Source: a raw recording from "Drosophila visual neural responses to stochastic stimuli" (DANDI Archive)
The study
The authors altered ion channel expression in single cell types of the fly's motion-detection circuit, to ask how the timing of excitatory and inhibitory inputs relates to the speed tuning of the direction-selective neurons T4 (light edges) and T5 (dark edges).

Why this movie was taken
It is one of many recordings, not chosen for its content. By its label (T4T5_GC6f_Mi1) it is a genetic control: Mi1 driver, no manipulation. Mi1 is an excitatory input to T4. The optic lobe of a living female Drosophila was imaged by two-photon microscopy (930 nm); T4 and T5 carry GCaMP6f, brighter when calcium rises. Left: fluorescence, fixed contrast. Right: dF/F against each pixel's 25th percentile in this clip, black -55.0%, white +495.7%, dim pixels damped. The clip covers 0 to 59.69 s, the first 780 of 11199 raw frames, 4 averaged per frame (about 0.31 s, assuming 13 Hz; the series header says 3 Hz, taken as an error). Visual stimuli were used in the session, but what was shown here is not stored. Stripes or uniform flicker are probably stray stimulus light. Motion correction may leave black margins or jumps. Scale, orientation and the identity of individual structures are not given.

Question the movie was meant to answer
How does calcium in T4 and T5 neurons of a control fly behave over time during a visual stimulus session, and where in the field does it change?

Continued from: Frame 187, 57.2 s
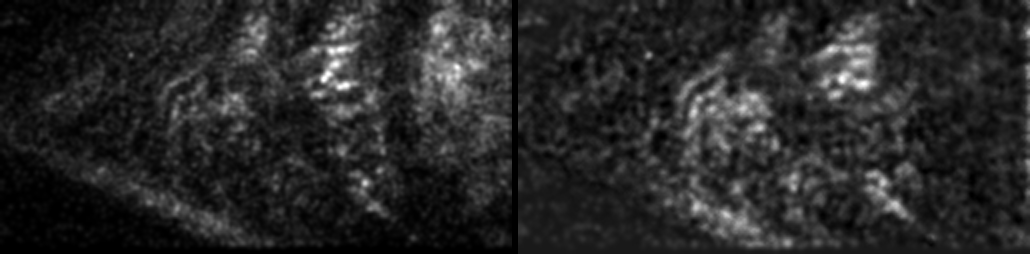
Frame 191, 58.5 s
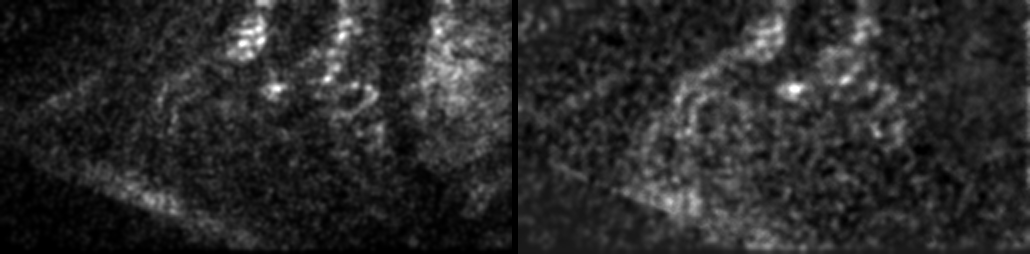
Excitation is leaving the first T4/T5 processes and reaching a compact site between patch and band, probably as the repeated stimulus enters the next receptive fields. The patch beside the curves shrinks from its far side, leaving one spot nearest the band at 57.8 s, then is largely lost by 58.2 s. Faint signal appears between patch and band at 57.8-58.2 s, and by 58.5 s the compact site has the strongest dF/F in the field. The stepwise handover suggests successive columns or parts of one neurite.

The upper cluster strengthens from 57.5 s while the curves fade slowly, and band streaks dim after 57.5 s to a few spots, so drive ends at different times. Patch loss before compact-site onset matches 9.5-10.8 s, about 48 s earlier, more clearly than the second repeat. However, the lower margin shifts and the compact region's texture changes, so refocusing may add to the faint band loop visible at 58.5 s.

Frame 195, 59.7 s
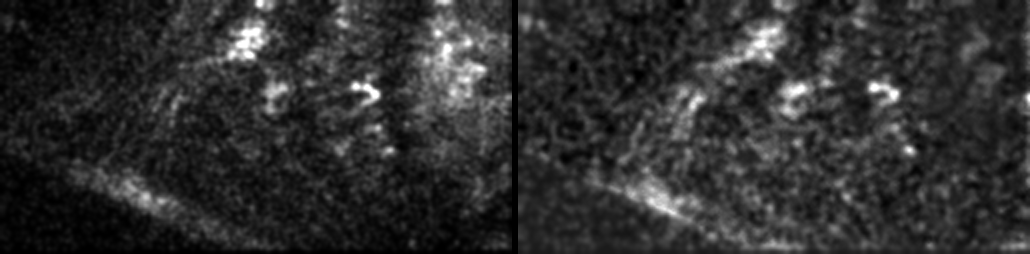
Calcium entry is passing to the band column facing the compact region and toward the lower margin, while T4/T5 processes in the broad field stay driven. Puncta farther from that margin, in the neighbouring column, fade and are largely lost by 59.1 s. The faint loop seen at 58.5 s becomes a sharp hook that is brightest at 59.7 s, when small puncta beyond it also light. This makes the loop more likely the start of a real response than the refocusing effect suggested earlier.

The compact site widens and peaks near 59.1 s, then weakens slightly as an adjoining lobe nearer the lower margin brightens, probably a neighbouring column or another part of the same neurite. The upper cluster remains strong, while the curves peak near 59.1 s and then blur.

The change of column, the hook and a rising compact region match 11.1-12.3 s, 48 s earlier, supporting a repeated light-edge stimulus that changes direction or position partway. The compact region is now about 45% above its resting level, a real but late response that its high baseline hides in dF/F. The clip ends before this response decays.

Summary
T4 and T5 compare differently timed inputs, so an edge moving in the preferred direction depolarises them and opens calcium channels. GCaMP6f reports that entry. Here the population alternated between rest and bursts in small, selected sets of processes, and the bursts followed the display.

Background light outside the tissue, probably stray light from the screen, was low to 8 s, rose over 8-14 s, stayed high to 20 s, fell by about 26.5 s, rose again over 32-37 s, fell over 44.6-49.7 s and was rising once more at the end. Three other flies show the same timing. During each brightening, curved processes, a patch, a compact site, an upper cluster and the lower margin lit, with parts of the punctate band. During each dimming, a different set lit: a patch near the upper margin, a broad-field cluster, a thin process and other band puncta. The cluster also lit at 1.2-3.4 s. Steady light or dark left nearly everything quiet. Since T4 prefers brightness increments and T5 decrements (PMC5582866), the first set is probably T4 and the second T5, with both represented in the band.

The sequence of 8.3-12.3 s returned closely at 56.3-59.7 s. The one at 32.3-36 s used the same sites in a different order.

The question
The movie answers much of it. Calcium in this control fly rises within about a second, passes between neighbouring sites over several seconds as the light level changes, and returns to baseline when it is steady. Changes concentrate in the two columns of the punctate band and in the curves, patch, compact site, clusters and margins of the broad field. The compact region rises by about 40-50% late in each brightening and hardly at all during dimming, although dF/F shows this weakly because its baseline is high. The clearest evidence is 8.3-13.2 and 56.3-59.7 s, and the handover toward the lower margin at 45.5-46.5 s. Tissue shifts near 0.6-2.8, 23.7-25.2, 27.1-28.3 and 47.1-52 s blur the dark responses. Without the stimulus record or a manipulated fly, direction and speed tuning cannot be judged.

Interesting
1. The light-edge response repeats closely after 48 s but only loosely after 24 s: the compact site leads at 32.3 s and lags at 10.8 and 58.5 s, and the strongly driven band column changes. The two dimmings differ in a similar way. The display probably alternates edges moving in different directions. I am confident of the difference, less of its cause. Test: align all 11,199 frames to stimulus logs and compare site latencies.

2. Tissue shifts recur while the scene is dimming or dark, about 23 s apart. The same phase shows shifts in some other flies, though one also moves during brightening. The fly may move in response to the stimulus, so refocusing could imitate part of a repeatable response. Confidence is low to moderate. Test: film behaviour, add a calcium-insensitive red marker and image several depths.

3. Processes driven by brightening and by dimming occupy mostly separate places in the broad field but overlap in the punctate band, where two columns are recruited in turn. The band could be lobula plate layers, where T4 and T5 axons with the same preferred direction meet, and the broad-field strips dendrites or axons of one cell type. The separation is clear, the anatomy a guess. Test: show single edges in four directions and register the plane to a neuropil stain.

